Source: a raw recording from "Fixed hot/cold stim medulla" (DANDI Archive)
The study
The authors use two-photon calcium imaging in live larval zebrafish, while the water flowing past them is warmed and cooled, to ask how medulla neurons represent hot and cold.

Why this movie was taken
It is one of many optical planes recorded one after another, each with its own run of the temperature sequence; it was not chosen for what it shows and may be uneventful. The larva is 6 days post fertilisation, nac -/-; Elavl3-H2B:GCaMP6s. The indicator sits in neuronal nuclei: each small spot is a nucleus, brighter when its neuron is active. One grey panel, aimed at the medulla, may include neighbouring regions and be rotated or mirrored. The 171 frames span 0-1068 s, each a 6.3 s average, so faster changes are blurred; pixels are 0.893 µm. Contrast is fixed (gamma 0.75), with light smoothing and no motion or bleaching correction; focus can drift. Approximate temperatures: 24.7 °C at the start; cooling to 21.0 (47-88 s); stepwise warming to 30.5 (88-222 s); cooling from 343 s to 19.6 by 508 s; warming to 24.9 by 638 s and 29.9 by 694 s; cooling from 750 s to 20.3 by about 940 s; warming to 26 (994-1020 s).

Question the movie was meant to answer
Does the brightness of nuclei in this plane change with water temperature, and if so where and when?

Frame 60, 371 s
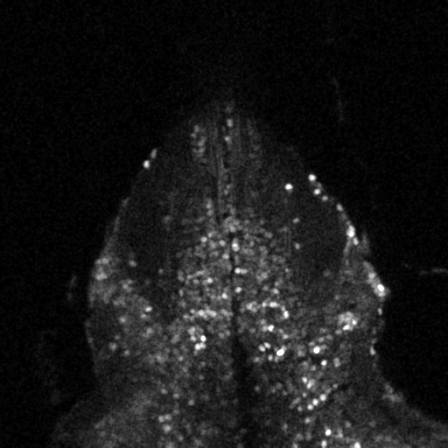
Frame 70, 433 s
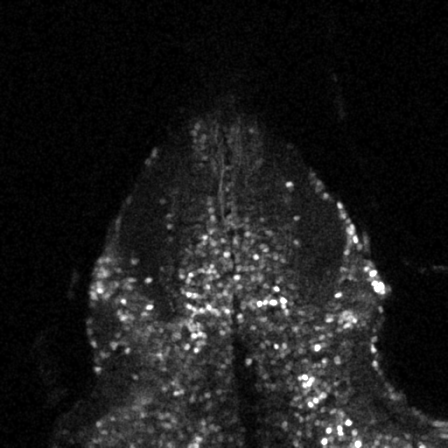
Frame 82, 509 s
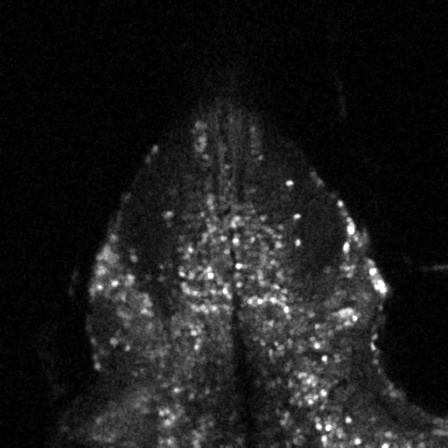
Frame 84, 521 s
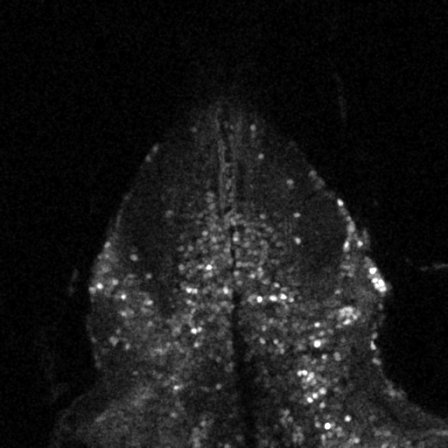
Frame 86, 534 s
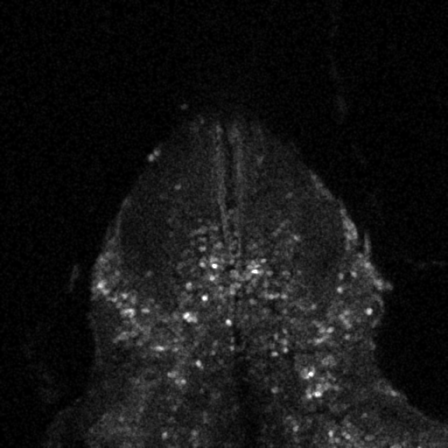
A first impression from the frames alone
Rows may combine cooling rate with cold level. Seen: both rows brighten at 352 s, with water still near 29 °C and cooling fast (about 5.4 °C per minute). In the last cooling (about 3 °C per minute, then slower) only a weak row appears over the same range, and strong rows appear below about 23 °C. Some row cells also persist when cooling has slowed or stopped. Neither a pure derivative signal nor a pure cold threshold explains all of this. Inference: convergence of phasic and tonic cold inputs, or habituation between ramps.

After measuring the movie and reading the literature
Fast cooling from hot recruits hindbrain cells early
In one fish, 8 of 17 hindbrain row nuclei brightened within seconds when water began cooling quickly from about 30 °C, while none of those 8 did so in a slower cooling from 30 °C and only 2 of 8 stayed bright in an equally fast cooling from 25 °C, so cooling speed and cold level alone do not explain them and the cause is untested.

The first reader saw rows of nuclei light up early in the second cooling, near 29 °C, but late in the slower third cooling, and proposed that the cells combine cooling rate with cold level.

The observation holds for part of the rows. Of 17 row nuclei, 8 rise at 352-384 s, the step falling between 346 and 358 s. None of those 8 rises in the slow cooling from 30 °C over the same range. Plane 14, run separately, agrees: 17 of 24 midline nuclei step, and 1 of these rises in the slow ramp.

The interpretation is only partly right. The first cooling was overlooked: as fast as the second and reaching 21 °C, it left only 2 of 8 row steppers raised (2 of 17 in plane 14), after a two-frame burst. Rate plus level predicts a strong response there, and habituation alone predicts the strongest. For six medial cells the interaction model did not beat its null, though rate alone did (0.51). Other, lateral row cells respond to cold in every ramp; a threshold near 24 °C nearly suffices for them, with some support for a rate interaction.

The stepping cells also join field-wide bursts in steady warm (729 s) and steady cold water (980 s). I first took a shared state as the cause. Splitting the distant nuclei spoke against that: 216 non-steppers hardly change at the onset, while 63 steppers double. So the onset belongs to a subset, 101 of 427 nuclei. My preferred account, about 45%, is recruitment by fast cooling from a warm-adapted baseline; movement, order and history remain untested, because each run has three ramps in fixed order and no tail record.

Several results limit the claim. Focus slides in warm water to about plane-14 tissue, so warm silence and the apparent switch-off on rewarming cannot be read; non-steppers fade equally then. A quarter of steppers, 24 of 101, lose over half their step by 470-500 s. Plane 9 shows the opposite asymmetry (22 vs 45), plane 0 a weak one, and two other fish none clear, at unmatched depths. Averaging to 6.3 s hides single swim bouts and blurs onset but does not create a ramp-specific step.

The nearest paper opened, PMC10310322, already reports slope-coding and temperature-by-behaviour neurons in larval zebrafish. What may be new is the dependence on starting temperature in these ventral cells, shown in one fish. The source paper could not be located.

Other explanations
1. Cooling rate combined with cold level (first reader). For: ramp 2 vs ramp 3a; rate alone beats its circular-shift null (0.51 vs 95% 0.13) and is the best temperature-only model in that test for medial cells; level plus rate 0.42 also beats its null (0.30). Against: only 2 of 8 row steppers rise late in ramp 1 at the same rate and 21 °C; the interaction term is inside its null (0.19 vs 0.38). About 20% for stepping cells. For lateral cells the group interaction fit is 0.75 (null maximum 0.49), but only 3 of 5 single cells exceed 0.2 and a 23.9 °C threshold alone reaches 0.61: about 40%.

2. Movement or arousal state set off by ramp 2. For: bursts at steady temperature, shared variance. Against: far non-steppers do not change at onset; the onset recurs at the same stimulus phase in plane 14. About 20%; not testable without tail data.

3. Habituation between ramps. Against: the first ramp was the weakest, and ramp 3b reached 1.46-1.52 in medial cells. About 5% alone; it could still reduce ramp 3a.

4. Focus, motion or averaging artefact. Under 10% for the ramp differences. Focus slip is large in warm water and does account for part of the apparent warm silence and switch-off. Against it for ramps: image correlations 0.89 (ramp 1 vs 3b) and 0.79 (ramp 2 vs 3a, lower partly because activity differs); adjacent depth shows the same pattern. The 6.3 s averaging limits onset timing and hides bouts; the display clips at 255 and so compresses the brightest cells; neither makes a ramp-specific step.

5. Temperature record is piecewise and fish lag unknown: thresholds could shift, but ramp 1 reached 21 °C.

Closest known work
Nearest: PMC10310322 (opened by keyword). Larval zebrafish, temperature stimulus, nuclear indicator; reports classes responding to slow heating and slow cooling, a hindbrain-enriched class computing heating rate, and neurons jointly driven by temperature and swimming. Left as new: the passages read do not describe these ventral rows, nor a step at cooling onset from about 30 °C that is largely missing in an equally fast cooling from 25 °C.

PMC12151342 (opened by keyword): swim generation depends on temperature derivative; mixed-selectivity neurons. Relevant to the movement rival; no such rows in passages read.

PMC10624821 (opened by keyword): Drosophila neurons track rate of temperature change, TLHONs with higher steady firing in cold; transient, and threshold above 0.2 °C/s against about 0.09 °C/s here.

PMC10770330 (opened by keyword): C. elegans ASH calcium and avoidance scale with cooling rate, up to 2.7 °C/s.

PMC5985529 (larval zebrafish paper cited there): not in the open collection, not read.

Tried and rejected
Level, rate, additive, interaction, drop-from-baseline and sigmoid-threshold models at lags of 3-60 s (drop and sigmoid on narrower sets), leave-one-ramp-out, with circular-shift nulls for the linear ones; a check crashed in its model section. Dropping burst frames did not rescue threshold models. Withdrawn after a check: a latch that switches off on rewarming (confounded with focus slip and equal in non-steppers), and a field-wide state as the cause of the onset (216 far non-steppers barely change). Bleaching: late responses as bright as early ones. The 77-78 cell selections use the ramp difference and are circular; counts of ramp 2 steppers and the reverse count (96 vs 10) are the ones to trust.

